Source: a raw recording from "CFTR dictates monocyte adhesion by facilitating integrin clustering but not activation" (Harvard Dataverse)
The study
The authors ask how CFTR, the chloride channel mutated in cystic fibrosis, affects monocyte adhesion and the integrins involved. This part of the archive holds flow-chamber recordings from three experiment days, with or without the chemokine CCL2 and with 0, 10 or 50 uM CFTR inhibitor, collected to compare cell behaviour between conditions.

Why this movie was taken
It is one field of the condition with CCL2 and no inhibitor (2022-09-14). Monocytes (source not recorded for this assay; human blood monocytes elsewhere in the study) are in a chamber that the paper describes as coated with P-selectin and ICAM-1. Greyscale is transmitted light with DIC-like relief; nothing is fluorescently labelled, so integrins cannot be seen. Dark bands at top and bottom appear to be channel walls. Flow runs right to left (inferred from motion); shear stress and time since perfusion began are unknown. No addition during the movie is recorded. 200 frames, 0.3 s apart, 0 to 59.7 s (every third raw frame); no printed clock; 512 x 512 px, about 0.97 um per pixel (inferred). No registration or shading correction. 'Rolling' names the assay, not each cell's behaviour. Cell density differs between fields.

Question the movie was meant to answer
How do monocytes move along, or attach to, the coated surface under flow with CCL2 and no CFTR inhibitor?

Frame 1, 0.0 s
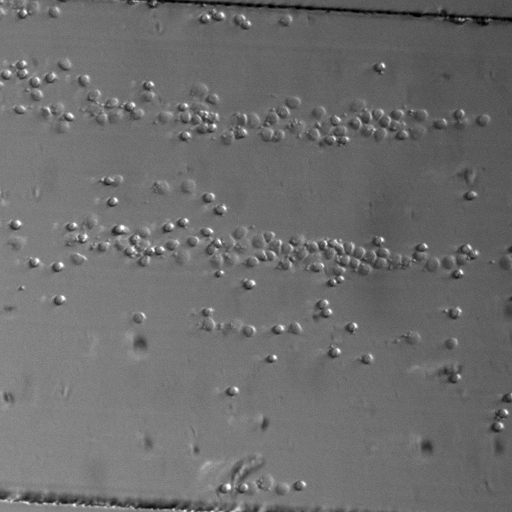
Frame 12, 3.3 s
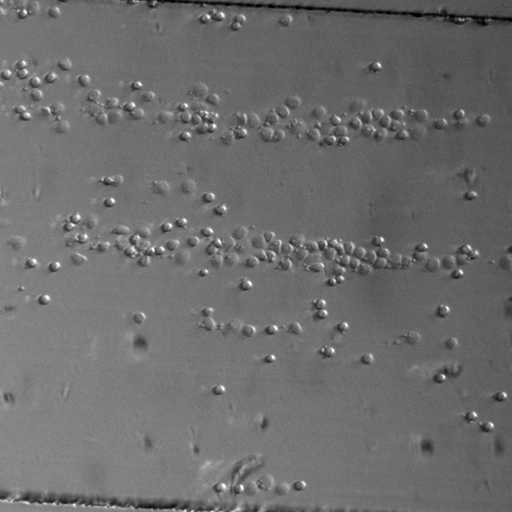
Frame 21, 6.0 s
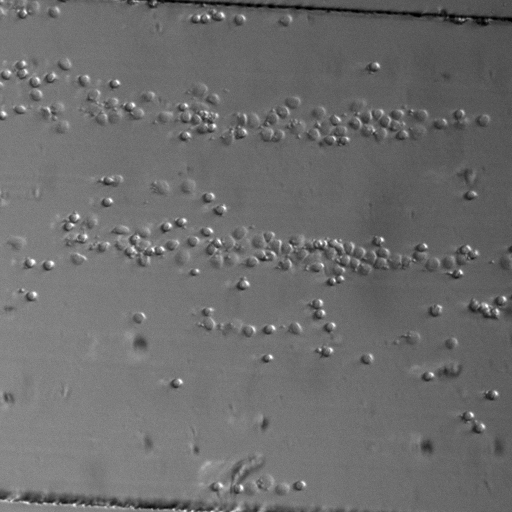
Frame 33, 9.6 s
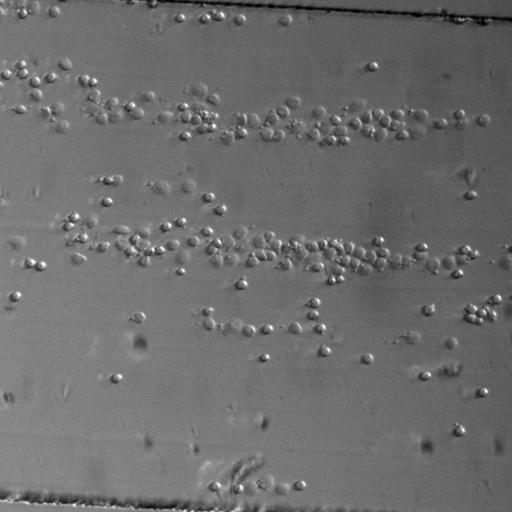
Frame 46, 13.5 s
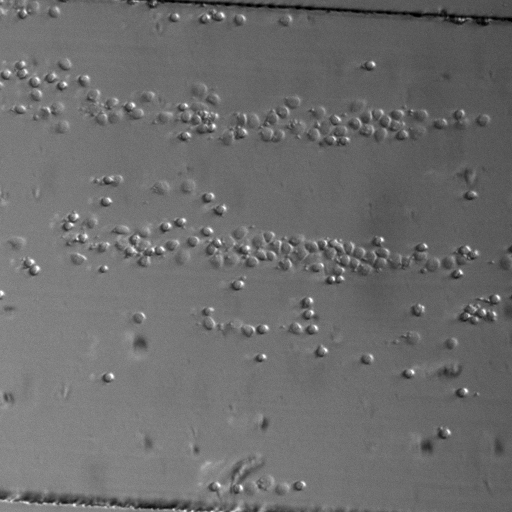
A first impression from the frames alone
Neighbouring rollers travel in different directions relative to flow; some drift steadily sideways. Seen (rough contact-sheet estimates): most rollers, including the small late arrival and the isolated roller below the lower band, move downstream while drifting a few degrees toward the upper wall, roughly along the tilted channel. The granule-bearing roller near the lower wall drifts persistently toward the lower wall (about 10 um sideways over roughly 170 um). The former leader runs about 10-15 degrees toward the lower wall before it stops. A later roller in the same lower region keeps the usual direction, so a purely local flow or coating effect is less likely. Inference: uneven adhesion patches, an eccentric attached granule, or spin about the axis normal to the surface could steer a roller. The notes mention off-axis twist but not net lateral migration. Not every granule-bearing cell drifts this way, so the granule link is tentative.

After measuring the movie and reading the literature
Some rolling monocytes hold courses oblique to flow
In a flow chamber, a minority of monocytes rolling on an adhesive surface drift more than five degrees to one side of the flow over tens to hundreds of micrometres, and whether the cell, the coating or its neighbours cause this is not settled.

First, what is not shown: the cause. No test here separates the cell from its coating and neighbours decisively, and adhesion was not measured.

A monocyte rolling on a selectin coating is expected to go where the fluid pushes it. Streaks from free cells give the local direction, about 3 degrees toward the upper wall in every band. The image does not drift and heading noise is about 0.4 degree.

Against that reference the first reader saw correctly. The granule-bearing roller near the lower wall runs about 11 degrees off the flow at first and about 3 later, ending some 30 pixels sideways. The former clump leader leaves at about 16 degrees. Others go the opposite way, up to +8 degrees. Across five movies 23 of 121 runs lie more than 5 degrees off with both halves on the same side; 98 do not, and CCL2 field 2 has none of 9. No null was computed for that count.

Is the course held? Weakly. Two stretches of one cell's path 40 pixels apart correlate at 0.24 (cell bootstrap 0.09 to 0.37, 90 cells). The relation is clear in the main field and CCL2 field 1, marginal in two movies and absent in the 10 uM inhibitor field, and under the strictest first filter no single movie reaches significance. The best case, a roller with no visible satellite in CCL2 field 1, holds about 7 degrees for 230 pixels.

Is place or cell responsible? Different cells crossing the same spot do not agree over 105 pairs (r = -0.03). Yet among well isolated cells the value is 0.12 (34 pairs) and then 0.50 (12 pairs), so coating patches remain possible. Deviation size also rises with material around the cell in two of five movies, which keeps contacts and wakes in play. The lower-wall roller did share granules with a neighbour at the start.

Granule steering fits two viewed cells but not the population: 20 of the 37 most lopsided cells drift away from their satellite, near chance, and overall rho is -0.15, p = 0.08, n = 146.

My best reading, at about 40%, is uneven adhesion or shape biasing a mainly random sideways walk in a minority of cells. Patchy adhesion on rolling HL-60 cells (PMC5349612) and sideways displacement along printed stripes (PMC3110418) are known. Weakly persistent individual headings on a coating without a printed pattern I did not find, in a limited search and without access to the source paper. Cells crossing the identical path would decide it.

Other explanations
1. Coating patches or edges steer cells (about 30%). For: printed stripes do this (PMC3110418); cells sit in streamwise bands here; r=0.50 in the 12 best-isolated same-place pairs. Against: r=-0.03 over 105 pairs. The later lower-strip roller followed a path about 10 px away, not the same one, so the reader's argument against a local effect is weak.
2. Contacts, wakes, or flow bent near the wall by adherent cells (about 20%). For: the lower-wall roller shared granules with a neighbour at first and straightened later; the leader left a clump and met a granule; |heading| rises with total signal around the cell in CCL2 field 1 (rho=0.83, p=0.002) and no-CCL2 field 2 (rho=0.29, p=0.013), not in the other three (0.22, 0.41, 0.14); that signal includes passing neighbours. Against: persistence remains at 28 px spacing. Streaks come from cells at unknown height and may miss near-wall bending.
3. Attached granule steers the cell (about 10% as a general rule). For: 2 cells viewed with the satellite on the upper side drift down; in the 10 uM field rho=-0.31, p=0.08. Against: a cell with no visible satellite drifts -7 deg over 230 px; pooled rho=-0.15, p=0.08, n=146; 20 of the 37 most asymmetric go away from the satellite. The index is contaminated by neighbours and shading.
4. Channel tilt, drift or tracking error: rejected.

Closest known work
Nearest, opened (passages): PMC3110418, HL60 cells rolling on inclined P-selectin stripes are displaced sideways along stripe edges. Same: lateral displacement of rollers, with free-cell trajectories as reference. Differs: no printed pattern here, and headings differ between cells. Also opened (passages): PMC5349612, adhesion of rolling HL-60 cells is patchy around the circumference and repeats each turn: a mechanism, but the passages read report no lateral heading. Not opened (abstract openings only): PMC4474963, simulated neutrophils with pseudopods on P-selectin; PMC13065618, tracking variables for neutrophils in a flow chamber. What is left as new: a measured, weakly persistent individual heading on a coating without a printed pattern.

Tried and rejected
Channel tilt, stage drift and tracking noise: excluded. A granule-steering rule: two clear examples, no significant population relation. First satellite index: dominated by relief shading, replaced in a check, still noisy.

Could data handling produce it? Using every third frame and 5-frame smoothing cannot create a net heading of tens of pixels; segments 40 px apart share no endpoint. The flow-angle choice shifts all headings in a movie equally, and movie means were subtracted for correlations; it does affect the 5 deg count, mostly in no-CCL2 field 2. Attached bodies can shift the detected centre by several pixels, and one 14 px jump occurred at a join; this is smaller than the largest drifts but may affect short runs. The top view hides cell height and rotation axis.

Sideways spread from 10 to 80 px grew 11- to 35-fold in all five movies, more than the 8-fold of a random walk, but few and different runs reach 80 px and smoothing lowers the short-lag value, so it is not used as proof. Permutation p values treat segments as exchangeable and are optimistic; the cell bootstrap is preferred. Missing tests: a null for the off-axis count, cells crossing the identical path, adhesion mapping. No condition effect is claimed. A check printed nothing and a check finished two movies; a check reran them.

